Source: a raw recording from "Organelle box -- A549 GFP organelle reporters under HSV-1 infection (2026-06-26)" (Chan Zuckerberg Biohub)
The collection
Live A549 human lung adenocarcinoma cells, each well carrying one GFP-tagged organelle marker, are left uninfected or given mCherry-tagged herpes simplex virus 1 (HSV-1) at MOI 3, and imaged every 3 h by spinning-disk confocal. For this marker there are 32 infected fields (wells B6, C6) and 9 uninfected fields (A6). Fields of one well may overlap and are not independent replicates.

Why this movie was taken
It is one infected field of many, not chosen for what it shows, and may be uneventful. Top left: GFP-tagged CLTA (clathrin-coated vesicles), a maximum projection that may not span the cells' whole depth. Top right: label-free phase, one plane. Bottom left: the virus's mCherry, which fills infected cells, one plane. Bottom right: Hoechst (DNA), one plane. Seven frames, at 0, 3, 6, 9, 12, 15 and 18 h after virus was added; 0.352 µm per pixel. Cells can move, divide or detach unseen between frames. Fluorescence has fixed contrast and gamma 0.7; the brightest parts can saturate. Bleaching, drift and focus are not corrected.

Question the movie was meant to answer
Do the clathrin marker, cell shape, nuclear DNA stain and viral mCherry signal change over 18 h after HSV-1 is added, and if so, when and in which cells?

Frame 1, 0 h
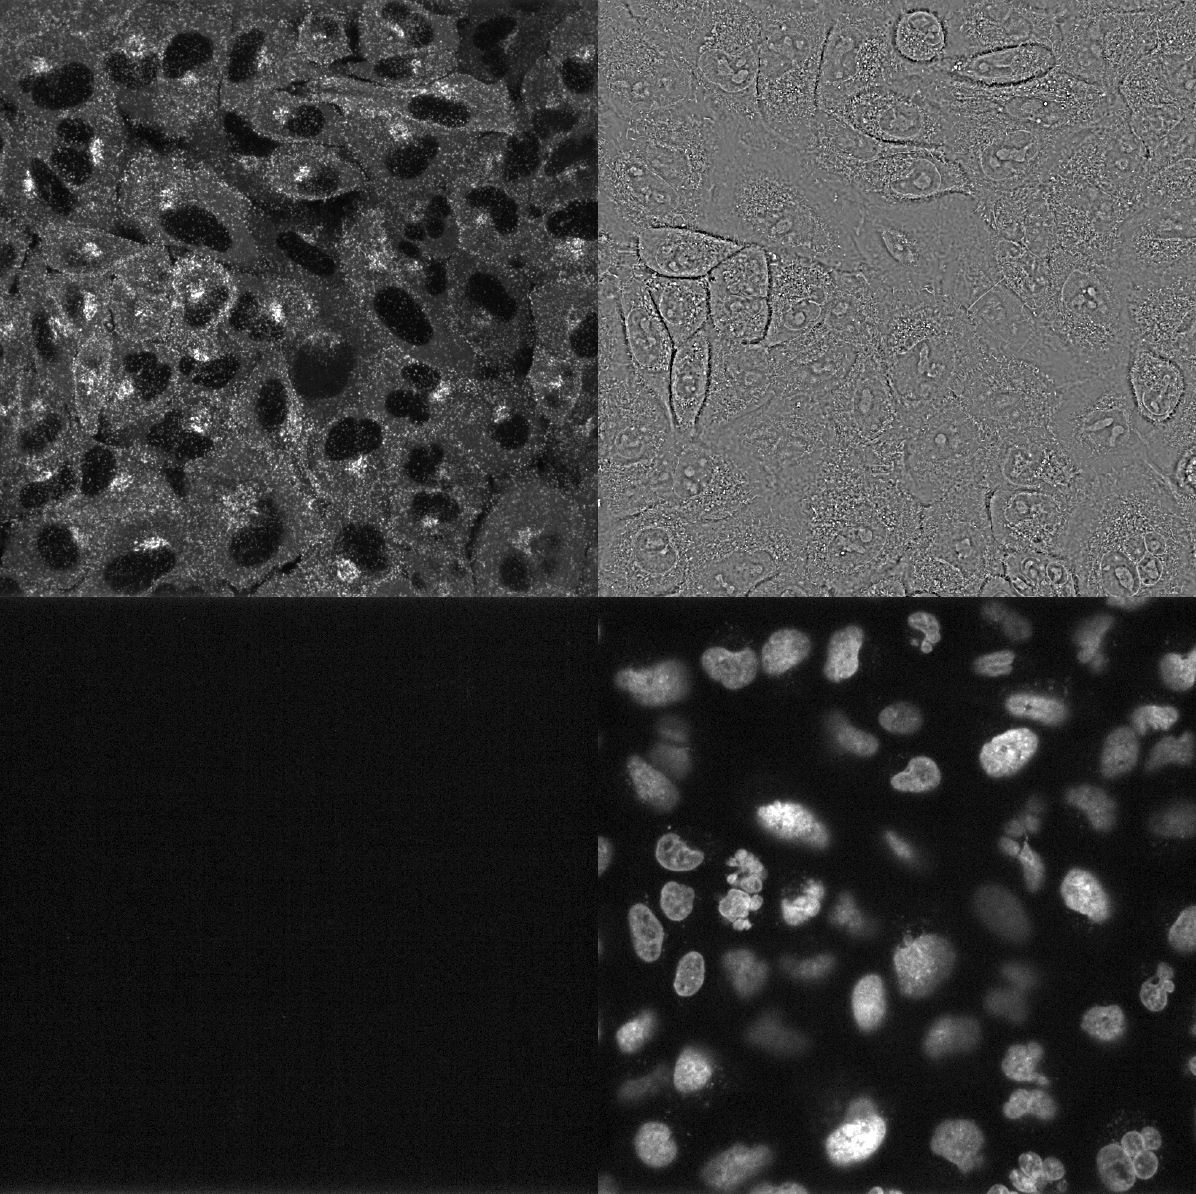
These A549 lung carcinoma cells form a crowded, nearly continuous sheet and are running ordinary clathrin traffic at the moment virus is added. CLTA, a clathrin light chain, is scattered as fine puncta, probably a mix of plasma-membrane pits and vesicles or endosomes. It also gathers in a bright patch beside many nuclei, where the trans-Golgi network and nearby endosomes normally sit; a diffuse cytosolic pool fills the rest, and nuclei largely exclude it.

In other work, HSV-1 capsids travel along microtubules to the nucleus, where viral DNA is transcribed and replicated, pushing host chromatin toward the rim. New capsids later acquire their envelope from trans-Golgi or endosomal membranes, so the juxtanuclear clathrin patch lies close to a route the virus exploits.

No cell yet shows mCherry above background, as expected before viral genes are expressed; this cannot tell which cells have taken up virus. Most cells are flat and spread, while a few are rounder or have sharper phase edges, including a group that may sit higher on its neighbours. Several nuclei are already lobed or split into clusters of small bodies, so those shapes cannot later be credited to infection. Hoechst differences between nuclei partly reflect focal height.

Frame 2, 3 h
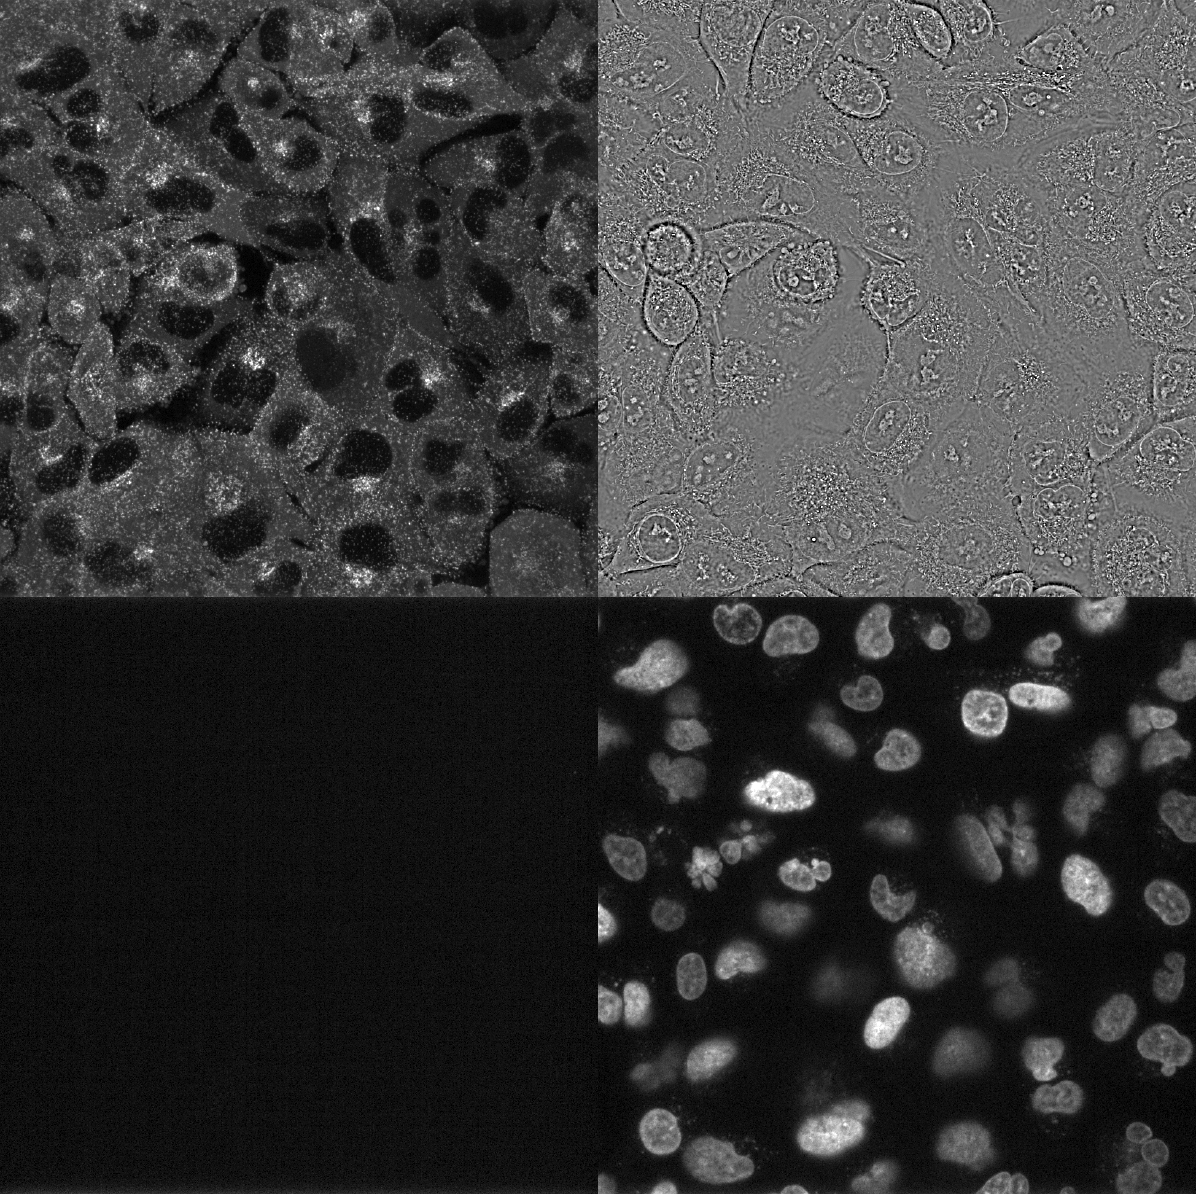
The cells are still trafficking clathrin much as before, and no virus-driven change can be identified yet. CLTA remains in fine puncta with juxtanuclear patches in many cells, and no cell shows mCherry above background. In other work, HSV-1 immediate-early and early genes are often active by 3 h, so this silence probably reflects a reporter that is still too scarce, immature or late-expressed to detect, rather than absence of infection.

The sheet is rearranging: several cells, including some in the sharp-edged group, have become rounder with stronger phase borders, and narrow gaps have opened between neighbours. Ordinary A549 motility or early loss of adhesion could both do this. One large cell with several small nuclei now shows smoother CLTA with few distinct puncta, which may reflect a change in its height.

Some nuclei have moved or turned and show crisper rims, but focus shifts explain this as well as early chromatin displacement. The clustered nuclei predate infection.

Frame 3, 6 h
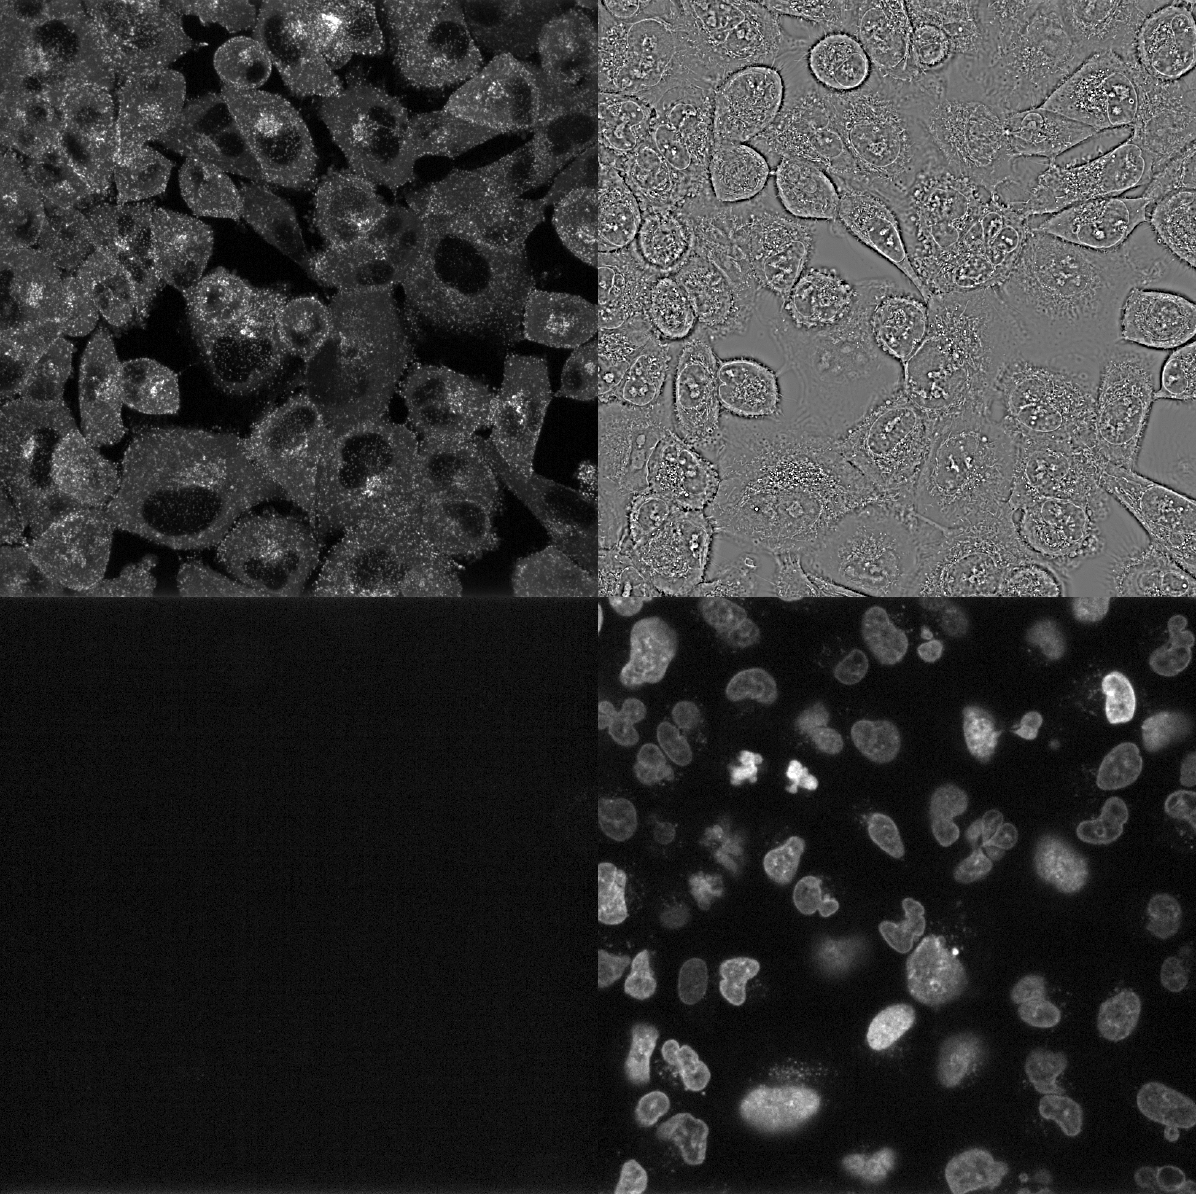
The cells are pulling in their edges, and the sheet is breaking up. Many have become compact, with sharp phase borders and tapered ends, leaving bare gaps where neighbours touched at 3 h, while some large cells stay spread. Cell cover has fallen from about 90% to 80%, whereas uninfected fields, which began sparser, filled in over the same hours. This favours contraction and weakened adhesion over ordinary motility. HSV-1 is known to round cells and break their contacts [PMC10317221].

The first traces of viral expression are probably here: about five cells, one already round, carry mCherry barely above background. Most compact cells show none, so infection cannot yet be assigned to them.

CLTA puncta persist, so clathrin structures have not broadly dispersed. In compact cells the signal is more crowded and often overlies the nucleus, probably because taller cells stack more vesicles in the projection.

One cell probably divided: where a bright, mottled nucleus lay at 3 h, two compact, lobed, brightly stained chromatin masses now sit in adjoining cells, resembling telophase. Apoptotic condensation is less likely but possible. Many other nuclei show clearer rims, which focus could explain as well as chromatin displacement.

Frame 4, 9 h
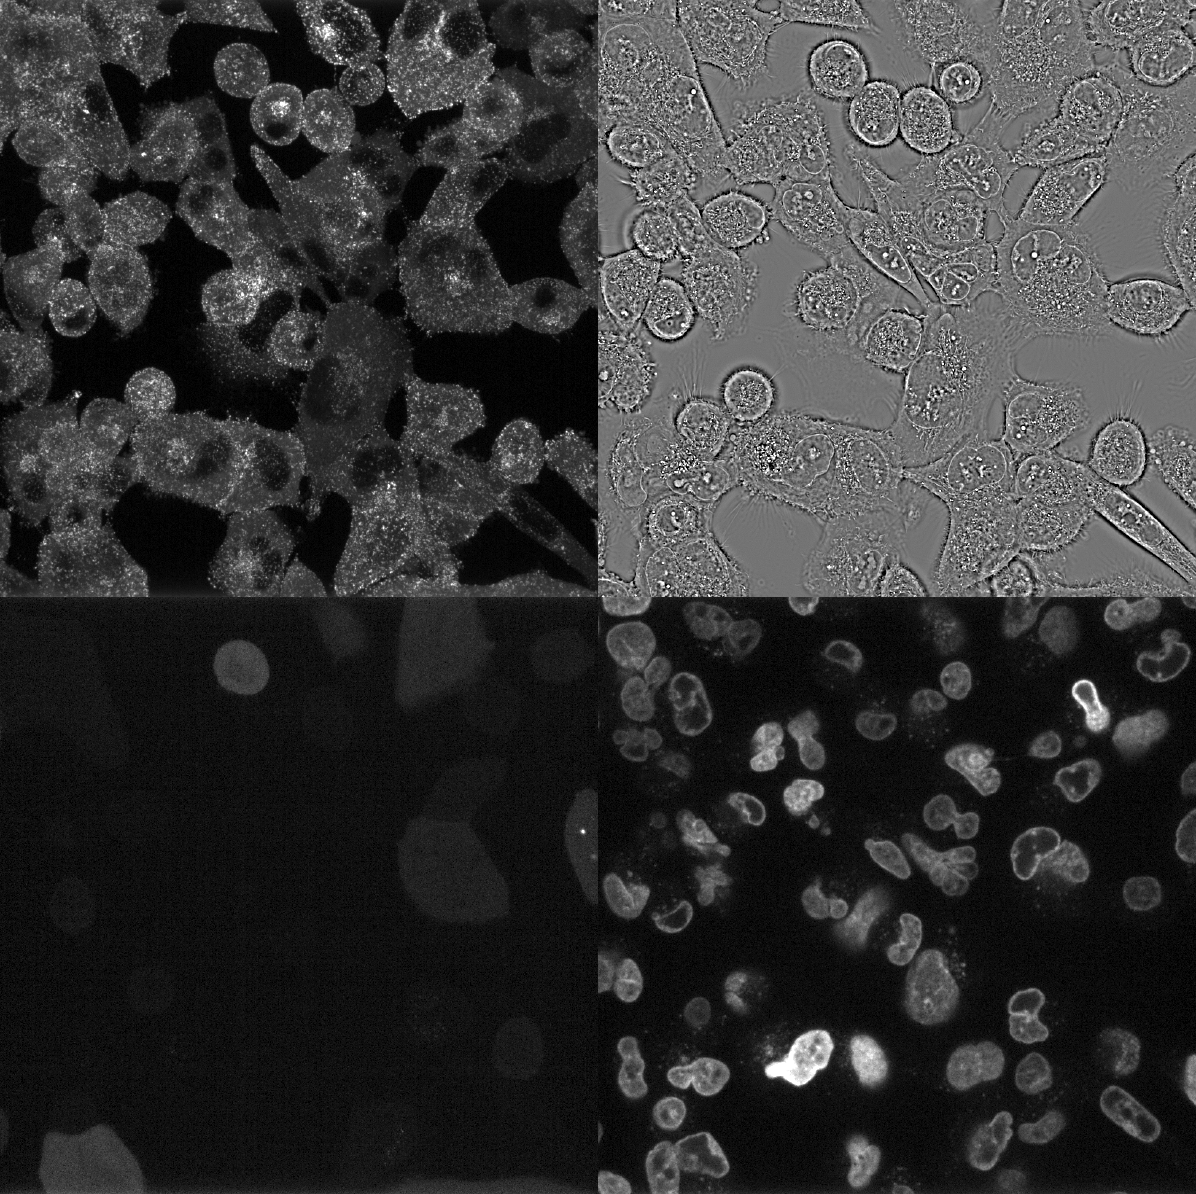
HSV-1 gene expression is now obvious, having risen from traces at 6 h. mCherry fills a minority of cells, about a fifth of the cell area, brightest in one round cell and one spread cell and faint in several others, so the infection is advancing unevenly. The round cell was already round when barely positive at 6 h, so it rounded before strong expression; whether rounding preceded the first trace is unresolved. Other round cells still lack mCherry, so rounding and reporter level are only loosely linked. A bright cell at the field's edge already has intense mCherry spots, and two dim cells have fine ones over their nuclei.

About a third of measurable nuclei now have Hoechst confined to a thin rim around a darker interior, including those in the bright round cell and a large, faintly mCherry-positive cell; such nuclei are rare in uninfected fields. Viral replication compartments displacing host chromatin probably explain this, although DNA content cannot be read from one plane. Some hollow nuclei sit in cells with little or no mCherry, suggesting the reporter lags infection.

One mCherry-dark cell instead has a solid, very bright, lobed nucleus, possibly early condensation. The sheet has retracted further, yet CLTA puncta persist in mCherry-positive cells, with no consistent clathrin change. The two condensed chromatin masses at 6 h are apparently now decondensed neighbouring nuclei, supporting division.

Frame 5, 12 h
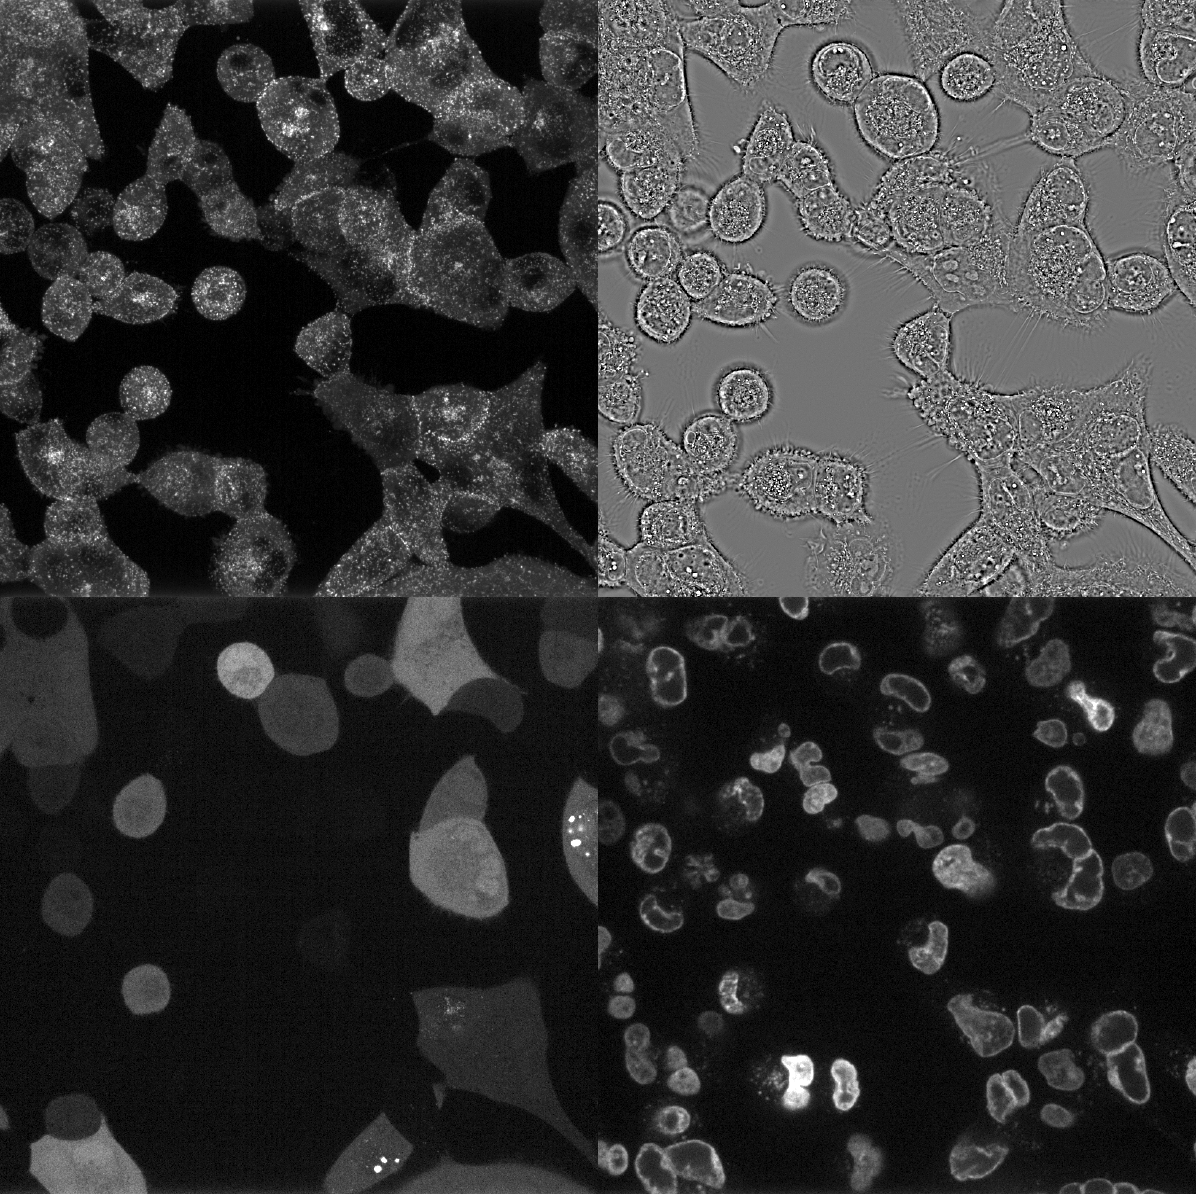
HSV-1 expression is now spreading through the field, from about a fifth of the cell area to over half. mCherry has risen sharply in cells already positive at 9 h and become detectable in many others, though still unevenly. One isolated round cell was round and barely positive at 9 h and is now bright, again placing rounding before strong reporter. Other round cells remain dark.

More nuclei are strikingly hollow, with Hoechst at the rim, supporting chromatin displacement by viral replication compartments. In the large infected cell, mCherry is higher over its hollow nuclei. In two other cells, spots seen at 9 h have become more numerous or brighter over their nuclei, possibly protein aggregates or viral assembly sites; one plane cannot distinguish these.

Two neighbouring round cells, only one faintly positive at 9 h, appear replaced by one larger, faintly mCherry-positive cell containing two nuclei. Fusion by viral glycoproteins is plausible, but unseen movement or overlap could explain it.

The sheet has retracted into islands edged with retraction fibres. The mCherry-dark cell with the very bright nucleus has contracted against its neighbour, and that nucleus is smaller and pinched in two, as in early cell death. CLTA puncta and juxtanuclear patches persist in dim and bright infected cells alike, so clathrin assemblies survive active viral expression, although trafficking rate is not measured.

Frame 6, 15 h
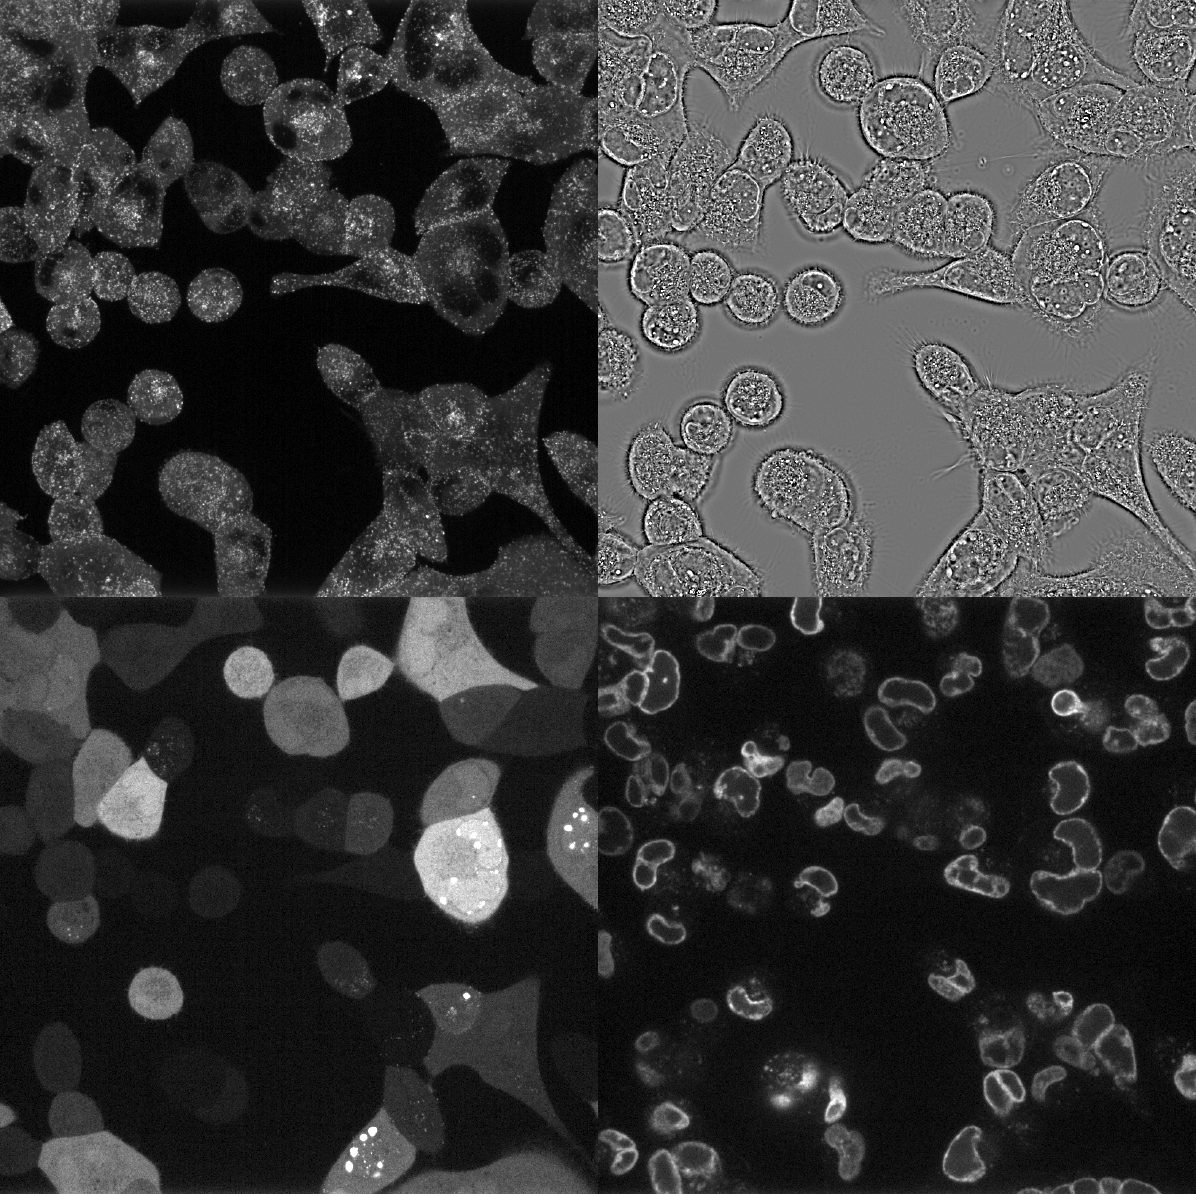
Viral expression is now widespread. mCherry has brightened in most cells already positive at 12 h and become faintly detectable in many that were dark, so late arrivals probably reflect slower or secondary infection. In the large cell with two hollow nuclei, overall mCherry rose strongly and bright spots appeared in and around those nuclei. Another cell's spots grew larger and more numerous within the outline of its hollow nucleus, favouring a nuclear location, perhaps sites where viral protein concentrates. Much finer spots mark several dim cells, so spots do not require a high reporter level.

The central island has contracted into rounded cells, with fewer retraction fibres around the islands. Yet two previously round positive cells became angular while brightening, so rounding may be partly reversible.

CLTA remains punctate. Its juxtanuclear concentration looks looser in some infected cells but persists in others, and nuclear voids are clearer in several; flattening or nuclear swelling could contribute. The very bright, pinched nucleus now appears as two small blurred bodies in a contracted cell with only a trace of mCherry. This fits condensation and fragmentation of a dying cell, although focus blurs it. The Hoechst speckles beside it were there at 12 h, so they are not new fragments.

